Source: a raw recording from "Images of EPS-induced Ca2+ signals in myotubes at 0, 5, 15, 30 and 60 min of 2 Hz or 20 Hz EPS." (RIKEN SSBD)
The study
Differentiated mouse C2C12 myotubes (cultured skeletal muscle cells) receive 2 Hz or 20 Hz electrical pulse stimulation (EPS) for up to 60 min as a culture model of muscle contraction. Calcium indicator fluorescence is recorded in short clips at nominal time points. Four clips are available, each of a different field: 2 Hz at 0, 5 and 30 min, and 20 Hz at 0 min.

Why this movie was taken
It is the 2 Hz clip at nominal 5 min. Grey is a calcium indicator (name unknown; GFP filter setting); brightening of a cell reports a rise in intracellular calcium, but differences between cells may also reflect indicator amount and thickness. Single panel, 10x, widefield (inferred), 1.29 µm per pixel, field 867 x 660 µm. 46 frames, 0.641 s apart, 50 ms exposure, 0 to 28.8 s of clip time. EPS is inferred to be on throughout, so there is no unstimulated baseline; pulse voltage and width are unknown. Sampling is slower than the pulses: pulse-locked signals would be aliased to about 2.3 s (3-4 frames), and single transients and twitches are not resolved. Contrast is fixed, gamma 0.8, no bleach correction; brightness cannot be compared between movies.

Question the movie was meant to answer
How does calcium signal behave over time, and from myotube to myotube, at the 5 min point of 2 Hz stimulation?

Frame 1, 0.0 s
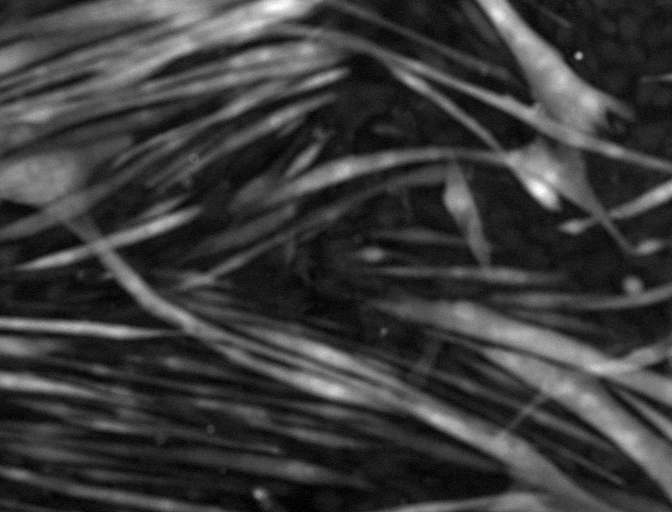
Skeletal myotubes fill this field: long syncytia formed when C2C12 myoblasts fuse, lying in locally aligned bundles that cross and diverge, with shorter spindle-shaped cells between them that may be unfused or only partly fused. In skeletal muscle generally, each effective pulse depolarises the membrane, the voltage sensor Cav1.1 opens RyR1 on the sarcoplasmic reticulum, and released calcium binds troponin to allow contraction. SERCA then pumps the calcium back. At 2 Hz a myotube has about half a second for this cycle, so its mean calcium depends on how well reuptake keeps pace with release and entry. Cultured myotubes differ in maturity, so some may follow the pulses while others barely respond.

About five minutes into stimulation, the indicator is visible in most myotubes, but unevenly. Broad myotubes and the swollen cell body at the left edge are bright, many thin neighbours are dim, and one compact spot beside the branched cell at upper right is brightest. Thickness, overlap and dye loading could explain much of this, so one frame cannot identify which cells have high calcium. Rounded brighter patches along some myotubes are probably nuclei or thicker regions. The clip tests whether each cell holds a steady level, drifts, or rises independently; individual twitches will not be resolved.

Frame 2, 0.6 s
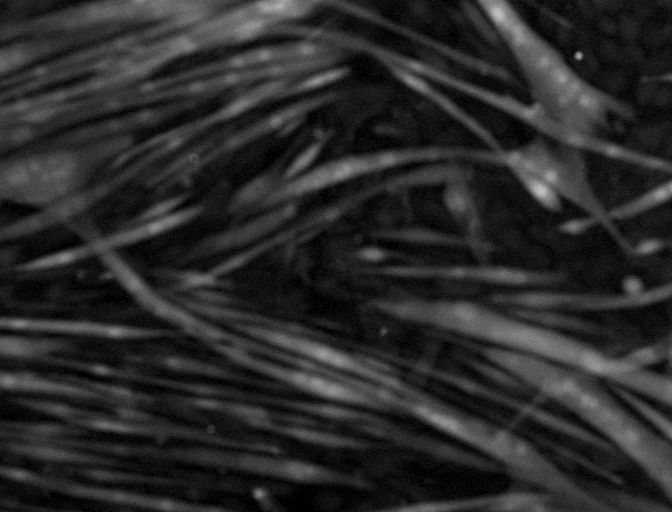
Many myotubes lost cytosolic calcium together over this interval, so the first frame probably caught them on or near a pulse-evoked transient and this one caught them later, with SERCA having returned calcium to the SR. The broad myotubes at upper right, the swollen body at left and the upper-left bundle all dim. The narrow-waisted cell below the arched myotube falls most, losing about half its signal above background. Short spindle cells, some thin myotubes and the small round particle at upper right dim by only about a tenth, all by the same proportion, so that part is a dip in lighting; the loss of a quarter to a half in the responders is calcium. The steady cells may be poorly excitable, or may have been sampled at similar levels twice.

Rounded spots now stand out in the dimmed cells, supporting their reading as nuclei: nucleoplasmic calcium may decay more slowly, or nuclei may simply hold more dye or be thicker. Some brightness I attributed to thickness or loading was therefore calcium. Two frames cannot separate a pulse-locked signal from a one-off decline; a rise recurring every 3–4 frames would favour the former.

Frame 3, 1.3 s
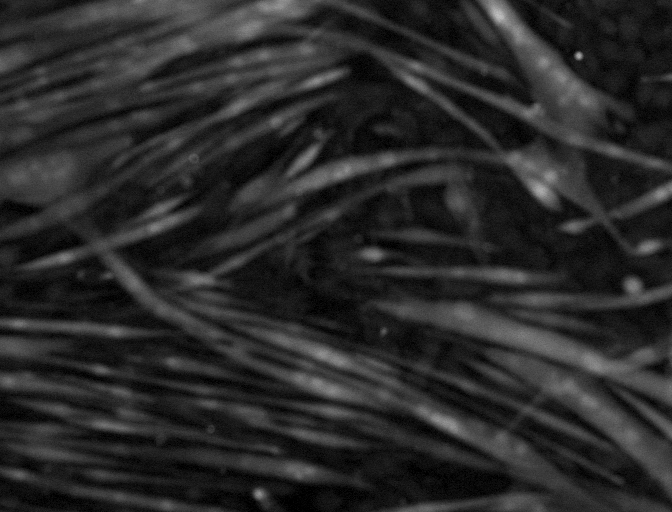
The responsive myotubes lose more calcium, mostly far less than over the first interval, which fits SERCA bringing the cytosol close to its lowest level between releases. The swollen body and the narrow-waisted cell lose only about a third of what they lost before. The two broad myotubes at lower right still fall by more than half of their first loss, so their clearance looks slower. The small rounded cell beside the thin myotube at right and several spindle cells hold steady, so the loss is again cell-specific.

A large fall followed by a smaller one is what a decaying transient would give. If the signal is locked to 2 Hz, each frame samples about 0.14 s later in the cycle, so these three frames would trace one decay in slow motion; if it is not locked, calcium really fell over 1.3 s. A rise within the next frame or two would favour locking. Nuclear regions remain the brightest parts of the dimmed myotubes, which still does not separate slow nuclear calcium from dye or thickness.

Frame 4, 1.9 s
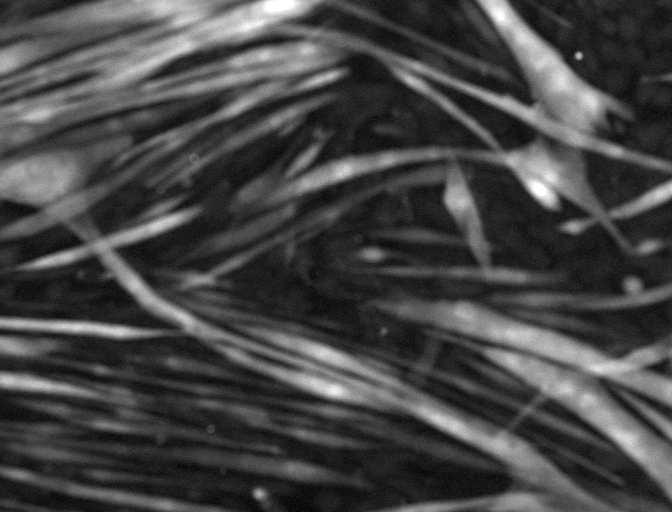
Many myotubes have released calcium together, reversing the two-frame decline. The upper-left bundle, the swollen body, the broad myotubes on the right and the narrow-waisted cell below the arched myotube all brighten within one interval. Cells with no visible contact rise together, which favours a shared trigger, most simply the pulse opening RyR1 through Cav1.1, over a wave passing from cell to cell. A rise three frames after the first fits 2 Hz locking, with this frame falling early in the cycle, but one recurrence does not prove it.

The response remains cell-specific: one long spindle cell below the swollen body brightens while its shorter neighbour hardly changes, and many thin lower-left myotubes stay dim. Nuclear spots fade into the brighter cytoplasm of responders, as expected if SR release fills the cytosol first and nucleoplasm lags; this modestly supports slower nuclear calcium, though dye retention remains possible. No clear shortening accompanies the rise.

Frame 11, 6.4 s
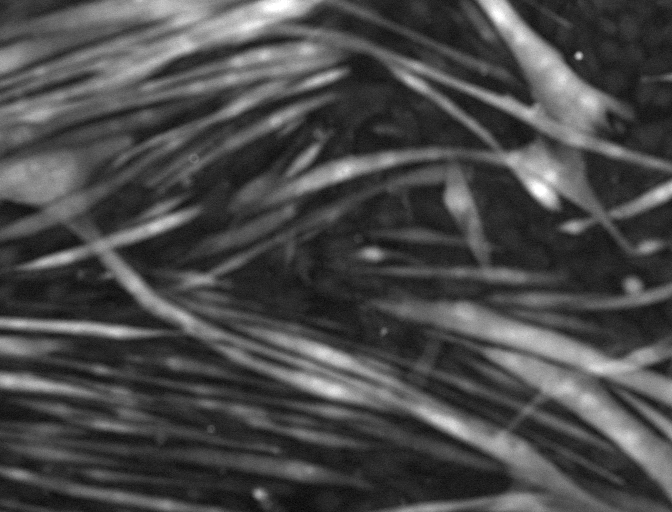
The responsive myotubes are still cycling calcium and have not settled at a sustained high level. After 1.9 s they cleared calcium to a low at 3.2 s, rose sharply at 3.8 s to their highest level so far, fell to another low at 5.1 s, then rose again at 5.8 s. These repeated shared rises, three frames apart, strengthen the case for a common trigger, most simply the pulses, with SERCA refilling the SR between releases. They come slightly early for exact 2 Hz locking at the nominal frame interval, so the pulse or frame timing may be a little off.

The last rise is staggered. The swollen body is high at 5.8 s and already falling at 6.4 s, whereas the lower broad right-hand myotube and the long horizontal myotube at the left edge barely move at 5.8 s and rise only by 6.4 s. The 5.8 s frame probably fell within the upstroke, before these later cells had responded. The narrow-waisted cell again fades almost into its surroundings at the lows and recovers. The small rounded cell at right and several spindle cells stay level, so responsiveness is a stable property of each cell over these seconds. Myotube outlines match those at 1.9 s, giving no sign of lasting shortening.

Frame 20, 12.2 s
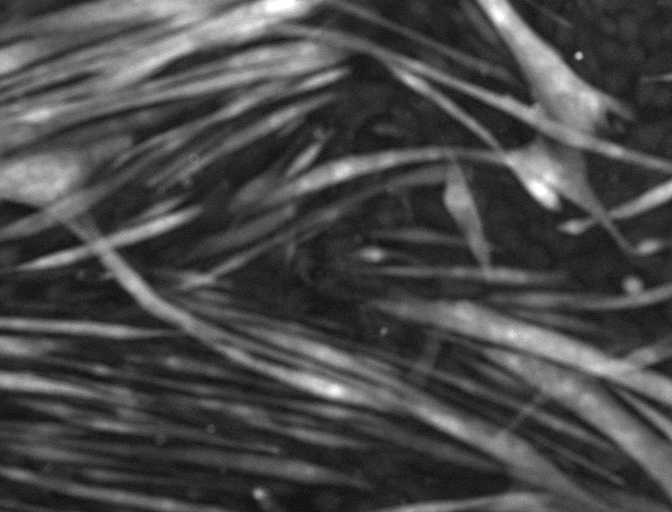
Myotubes that respond are still releasing calcium together and clearing it about 12 s into the clip. They rise at 8.3 s, 10.2 s and 12.2 s, each time within one frame, and clear in between with lows at 7.7, 9.6 and 11.5 s, the same abrupt rise and slower fall as before. The lows do not creep upward, so SERCA still keeps up, with no obvious calcium build-up. The rise at 8.3 s is lower than that at 10.2 s, as expected if it was sampled later in the decay.

The cells do not rise equally at 12.2 s. The swollen body is high, but the lower of the two broad right-hand myotubes and parts of the central diagonal bundle are much dimmer than at 10.2 s, while the upper broad myotube beside them is bright. The same cells lagged at 5.8 s, so this frame probably again falls within the upstroke, catching later myotubes before their peak; a missed or weaker response is less likely.

One thin lower-left myotube that ignores the shared rhythm brightens by itself from about 7.7 to 10.2 s, a slow local calcium rise that is probably spontaneous. The small rounded cell stays level, and myotubes hold their length and position, without sustained contraction.

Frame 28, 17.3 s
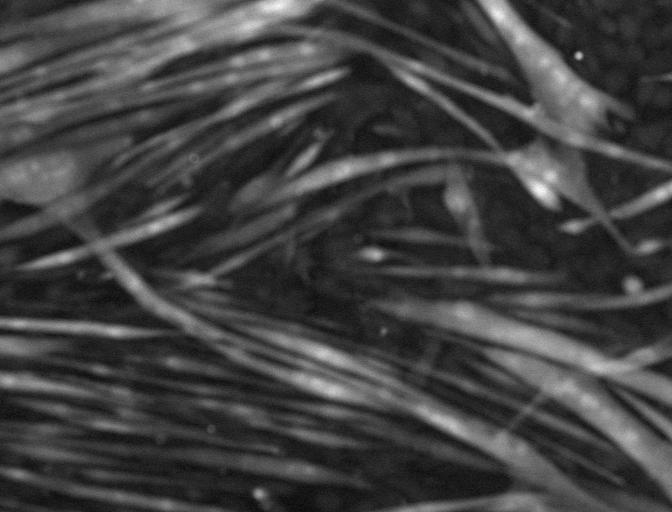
The responsive myotubes are still alternating between release and clearance, with no lasting change since 12.2 s: this frame is dimmer because it samples a decay. The late lower broad right-hand myotube peaks at 12.8 s, as the swollen body already clears, so it had not missed the 12.2 s response. All then fall to a low at 14.1 s, rise at 14.7 s, reach a trough at 16.0 s, jump within one frame at 16.6 s to about the 10.2 s level, and are already falling by 17.3 s. The matching peaks at 10.2 and 16.6 s and the equally deep troughs argue against obvious SR depletion or calcium build-up. Those peaks lie 6.4 s apart, three shared cycles of about 2.1 s, close to the aliased 2 Hz interval and favouring pulse locking.

The narrow-waisted cell and the swollen body swing about threefold above background and the lower broad right-hand myotube about two and a half times, so it responds well but later. The small rounded cell stays level. Nuclear spots reappear as the cytoplasm clears but are themselves dimmer at the trough, so they are not just fixed dye; lagging nuclear calcium fits, though widefield blur from cytoplasm contributes. Myotubes keep their outlines, without lasting shortening.

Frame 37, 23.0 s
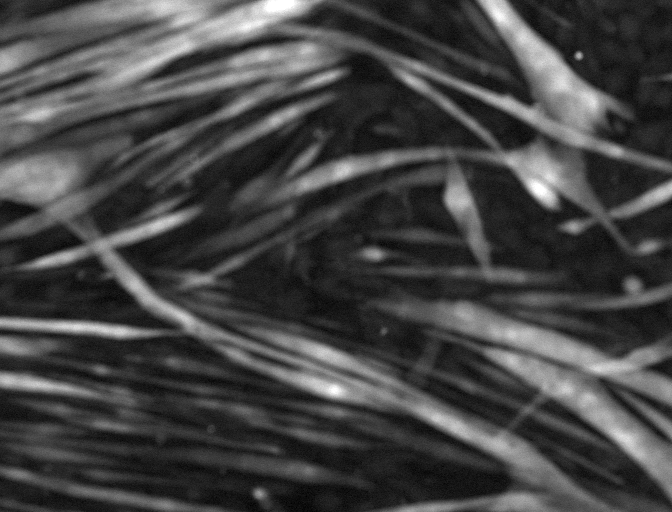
Responsive myotubes still release and clear calcium together at 23 s, with no lasting drift. They rise at 18.6, 21.1 and 23.0 s and clear between, with troughs at 20.5 and 22.4 s. At 18.6 s the swollen body is near its peak while the lower broad right-hand myotube is still below its own, the same stagger as at 12.2 s. At 23.0 s the swollen body, upper-left bundle, narrow-waisted cell and central diagonal bundle all rise within one frame. The return from equally deep troughs again argues against obvious SR depletion or calcium build-up.

One small cell behaves independently. The small spindle cell below the narrow-waisted cell had shown only slight fluctuations, but it brightens abruptly by about half at 22.4 s, when the responders are at their low, and has lost most of that by 23.0 s. Because it has not followed the shared rhythm until now, spontaneous calcium release is more likely than a slow response to the same pulses, though one brief event cannot settle this. The short spindle beside the long one below the swollen body stays level through the same frames and only looks brighter as its neighbour dims. Outlines stay unchanged, without lasting shortening.

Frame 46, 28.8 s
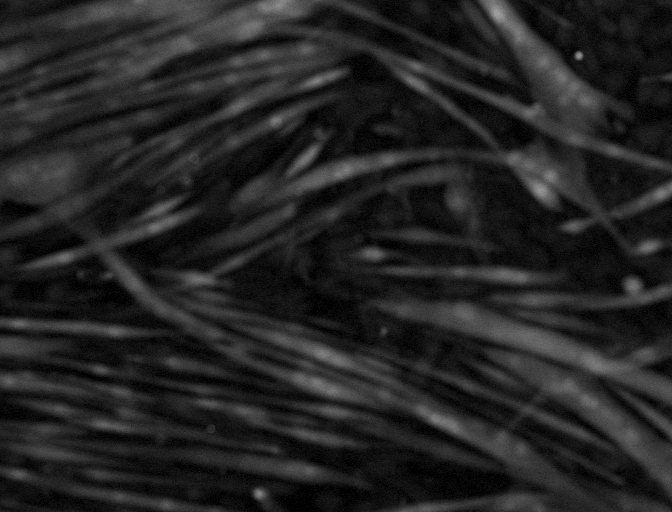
Responsive myotubes end the clip as they began it, clearing calcium between releases. They rise again at 25.0 s, where the swollen body reaches one of its highest levels, and decline to a low at 26.9 s. The swollen body, upper-left bundle and narrow-waisted cell then brighten together at 27.5 s, lose most of that rise by 28.2 s and reach a low at 28.8 s. The whole field, steady cells included, also darkens by about a tenth over the last two frames; allowing for this change in lighting, the final low equals earlier troughs, so it is not a deeper loss of calcium. The 27.5 s peak is lower than at 23.0 s, probably because it was sampled later in the decay.

The small spindle cell below the narrow-waisted cell brightens again at 25.0 and 27.5 s, now together with the responders, after peaking at their low at 22.4 s. It is therefore irregular, neither following the shared rhythm nor running opposite to it, which favours spontaneous calcium release. The short spindle below the swollen body stays level, as do the small rounded cell and many thin myotubes.

Over 29 s, calcium neither builds up nor fades obviously. Responsive cells differ mainly in size of swing and moment of rise, and myotube outlines show no lasting shortening.

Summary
C2C12 myotubes carry the calcium machinery of muscle: depolarisation opens RyR1 through Cav1.1, SERCA refills the SR, and the balance sets cytosolic calcium. That mechanism is known from other work; this movie shows only indicator brightness.

Here the responsive myotubes, including the upper-left bundle, swollen body and narrow-waisted cell, repeatedly gain calcium together within one frame and lose it over the next two or three. Peaks fall at about 1.9, 3.8, 5.8, 8.3, 10.2, 12.2, 14.7, 16.6, 18.6, 21.1, 23.0, 25.0 and 27.5 s, averaging about 2.1 s apart. These are probably faster pulse-evoked transients sampled slowly, not real 2 s oscillations. Troughs stay equally low throughout, so clearance keeps pace with release. Many spindle cells and thin myotubes stay level, and a few brighten irregularly by themselves. A lighting fluctuation of 10–15% either way affects the whole field, including the dark last two frames, and is not calcium. Outlines show no lasting shortening.

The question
The movie answers this largely. Calcium in responsive myotubes alternates between high and low throughout, without obvious build-up or loss. Peak heights vary, but almost entirely as expected from sampling different points of one repeating transient. Between cells, the narrow-waisted cell and swollen body swing more than threefold above background, the lower broad right-hand myotube about 2.5-fold, the upper broad one and the arched one about twofold, and the small rounded cell not at all. The lower broad myotube, part of the central bundle and a horizontal myotube at the left edge rise later than the rest. The spindle below the narrow-waisted cell brightens at 22.4 s, when the others are low, and at 25.0 and 27.5 s, when they are high. Absolute calcium, the true course of any one transient and any effect of five minutes' stimulation remain unanswered, because sampling is slow and there is no baseline.

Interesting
1. Peaks recur with a 3, 3, 4-frame spacing throughout, 0.30 cycle per frame against the 0.28 predicted at 2 Hz. Two other fields stimulated at 2 Hz share this rate, so pulses or frames are probably timed slightly off nominal. Sorted by position in the cycle, all frames fall on one transient: if locked at 2 Hz, it rises within about 50 ms and half-decays in roughly 0.11–0.15 s, with no alternating failures. Fairly sure; a true 0.47 Hz rhythm is not formally excluded. Test: image at 50 Hz or faster with pulse timestamps, then switch the pulses off.

2. Responders rise at slightly different moments, about 20 ms apart on that reconstructed cycle, and nuclear spots decay a little more slowly than nearby cytoplasm. Different thresholds or conduction paths could explain the first, and slow diffusion through the nuclear envelope the second. The timing differences are fairly clear, their causes guesses. Test: fast confocal imaging with a nuclear marker and a membrane-potential dye.

3. Large calcium swings come with no clear shortening; apparent shifts of 1–2 µm inside bright bundles cannot be separated from changing brightness. C2C12 myotubes often have poorly developed sarcomeres (PMC4650824), yet about 80% contracted under 1 Hz pulses in another culture (PMC3534077). Immature sarcomeres, firm attachment or movement too small for 10x could account for it. Low confidence. Test: fast, high-magnification displacement tracking with α-actinin staining and a myosin inhibitor.

